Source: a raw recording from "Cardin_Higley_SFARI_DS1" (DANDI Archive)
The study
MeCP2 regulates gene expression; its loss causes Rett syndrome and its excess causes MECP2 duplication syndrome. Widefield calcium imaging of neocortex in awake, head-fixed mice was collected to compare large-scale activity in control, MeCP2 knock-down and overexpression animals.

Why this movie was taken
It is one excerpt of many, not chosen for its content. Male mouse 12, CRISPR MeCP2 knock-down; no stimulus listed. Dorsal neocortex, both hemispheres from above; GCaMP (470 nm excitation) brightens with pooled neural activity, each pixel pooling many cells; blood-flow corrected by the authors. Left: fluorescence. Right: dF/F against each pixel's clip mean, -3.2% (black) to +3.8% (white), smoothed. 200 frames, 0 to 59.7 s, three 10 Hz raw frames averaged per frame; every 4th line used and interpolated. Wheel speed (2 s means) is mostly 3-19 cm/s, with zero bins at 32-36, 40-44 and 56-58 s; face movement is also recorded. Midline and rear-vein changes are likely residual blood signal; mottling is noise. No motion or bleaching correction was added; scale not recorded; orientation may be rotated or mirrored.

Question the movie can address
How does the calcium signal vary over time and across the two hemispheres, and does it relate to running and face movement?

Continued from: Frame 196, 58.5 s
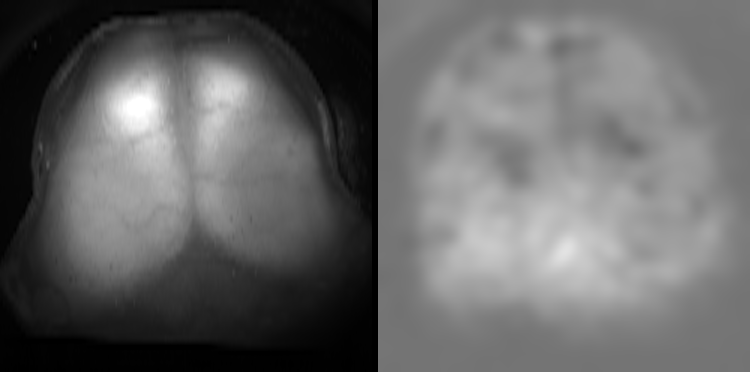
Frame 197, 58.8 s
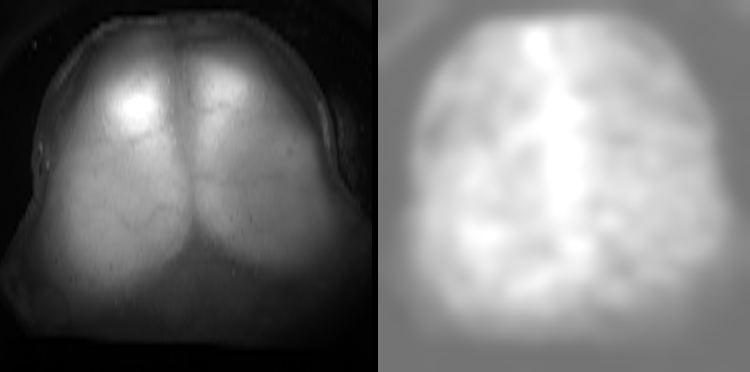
Nearly all of the dorsal cortex becomes strongly active in both hemispheres as running resumes, a second step on top of the widespread rise at 58.5 s. The paired patches in probable limb somatosensory and motor cortex, which only reached about their mean, gain another 2.5% or so and almost merge with their surroundings; visual cortex gains about 1.3%. Central cortex, having started lower, has now caught up. Widely shared arousal drive, joined by motor commands and limb feedback, could produce this. Visual cortex is also high on both sides, with the strongest lateral focus in the hemisphere with the brighter raw frontal patch.

The midline is less trustworthy: it goes from near its mean to the top of the scale along much of its length, where the anterior streak was very dark at 58.2 s. This probably reflects a posture-linked venous shift or brain movement, which may also inflate adjoining medial cortex. The broad lateral rise is better evidence of neural activity, though a shared blood contribution remains possible.

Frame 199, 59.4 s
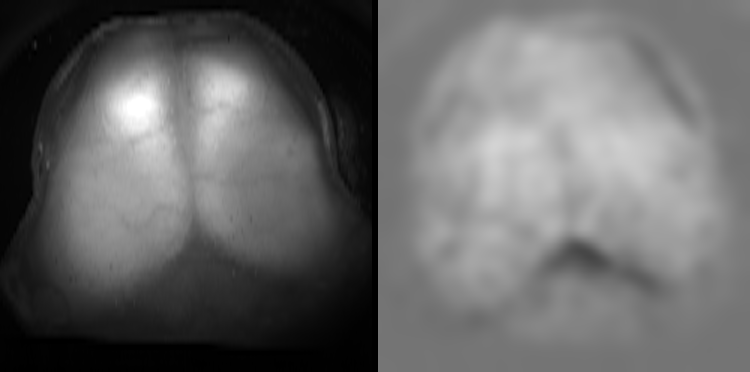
Cortex settles into a moderate, bilateral activation as running continues, with central areas now leading. At 59.1 s probable limb somatosensory and motor cortex, the areas that were low during the stop, still holds almost all of its peak, about 2.8% and 2.4%, consistent with returning limb feedback and motor commands. By 59.4 s these paired patches soften slightly, visual cortex has fallen to just over 1% and frontal cortex holds at about 1.5%. The outcome, visual cortex fading while central and frontal areas stay high, resembles the restart at 37.5 s, and sustained motor and somatosensory drive could carry it.

The widespread peak at 58.8 s fades unevenly. Frontal, lateral and visual cortex lose a third to a half of their height within 0.3 s, at the fast end for GCaMP decay, so blood or brain movement probably inflated part of even the lateral rise. In the same step the bright midline fades and the venous junction turns from very bright to dark; a dark band along one frontal margin by 59.4 s adds to the case for movement. The central pairs, lying away from these edges and decaying slowly, are the more credible neural response.

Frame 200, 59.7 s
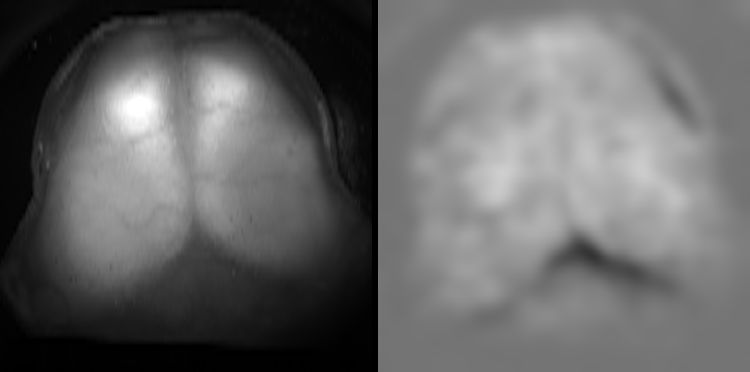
The cortex holds its moderate activation in both hemispheres as running continues, with little change overall. The central response becomes patchier: the broad paired rise in probable limb somatosensory and motor cortex weakens medially, leaving a smaller focus on each side, slightly more lateral. Sensory feedback from the limbs, or perhaps the whiskers, may now outweigh the initial motor and arousal drive, but a change this small over 0.3 s could be noise. Visual cortex stays about 1% above its mean.

The venous junction and one rear branch darken further while the far frontal edge brightens, so a posture-linked venous shift or brain tilt probably continues and could exaggerate the frontal rise.

Across the clip, the hemispheres mostly covary, and central cortex falls at all three stops and recovers around each restart. Face movement also drops at every stop, so running and facial movement cannot be separated as correlates here. Visual cortex follows the wheel only weakly, and its large bursts during running show that wheel motion is only part of the drive. Nothing here isolates an effect of MeCP2 knock-down.

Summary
Dorsal cortical neurons share callosal, thalamic and neuromodulatory input, so GCaMP signal, which pools their activity, tends to rise and fall in both hemispheres together. During early running, activity rose posteriorly (1.5 s), shifted to paired central and frontal areas (3.6-5.7 s), and jumped back to the rear (7.5 s). A strong bilateral visual burst followed at 20.7 s. Central cortex, probably limb somatosensory and motor, dipped while the wheel turned (19.5, 25.5 and 29.1 s). It stayed low for longest when running stopped (from about 32, 40 and 56 s), consistent with lost motor drive and limb feedback. At each restart visual and central cortex rose within about one frame of each other; visual cortex stood higher at first because it had fallen less. The second restart sustained activity for over four seconds (44.4-48.9 s). Uneven visual bursts appeared at 51.9 and 55.5 s, and the clip ended moderately active.

Rear veins, midline and frontal margins often switched within 0.3 s, as at 58.8-59.1 s. Measured sideways shift of the whole image is far below one display pixel, so residual blood signal, tilt or focus change are likelier distortions than sliding of the brain.

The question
Largely yes, as correlation. The signal varies over fractions of a second to several seconds, and the hemispheres covary strongly (left-right r 0.94 for central, 0.88 for visual cortex), with exceptions at 21.3 and 51.9 s. Across 2 s bins, central cortex follows both wheel speed (r 0.66) and face movement (r 0.77). It averages about 2.1% below its mean at stops and 0.4% above it during running. Visual cortex follows them less (r 0.20 and 0.40). Face movement falls to 17-23 at every stop against 29-46 otherwise, and wheel and face are themselves correlated (r 0.74), so their contributions cannot be separated, nor can 2 s means establish order. Central cortex also falls with rest in another recording of this mouse and in a control mouse, so the relation is not peculiar to knock-down. Blood limits confidence, and this one clip says nothing about a MeCP2 effect.

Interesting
1. Restarts look rear-first but probably are not. Half-rise times of visual and central cortex differ by less than about 0.2 s, and their frame-to-frame changes correlate best at zero lag. One arousal input may reach both together. Confidence is moderate, from three restarts at 0.3 s resolution. Align many restarts at the full frame rate to unaveraged wheel, pupil and face traces.

2. The dip at 29.1 s has the same map as the first stop (r 0.94 with 33.3 s), yet the wheel still averaged 5 cm/s. The 25.5 s dip also fell in a slow bin (7 cm/s). Brief pauses may explain them. Confidence is moderate for 29.1 s and low overall, since the slowest running bin (20-22 s) had no sustained dip and a bright junction accompanied the dips. Compare with limb video and two-photon imaging.

3. Two patterns recur. Posterior bursts at 1.5, 7.5, 51.9 and 55.5 s share one layout, with frontal cortex relatively low and paired bands at a frontal margin. The frames at 37.5 and 59.7 s, each just over a second after a restart, also match closely (r 0.88). A stereotyped movement may engage cortex and shift venous filling or the brain together. I am fairly sure of the recurrence, not the cause. In mouse cortex calcium-insensitive GFP also changes at running onset (PMC12119086), so test with body video, the reflectance channel and GFP mice.

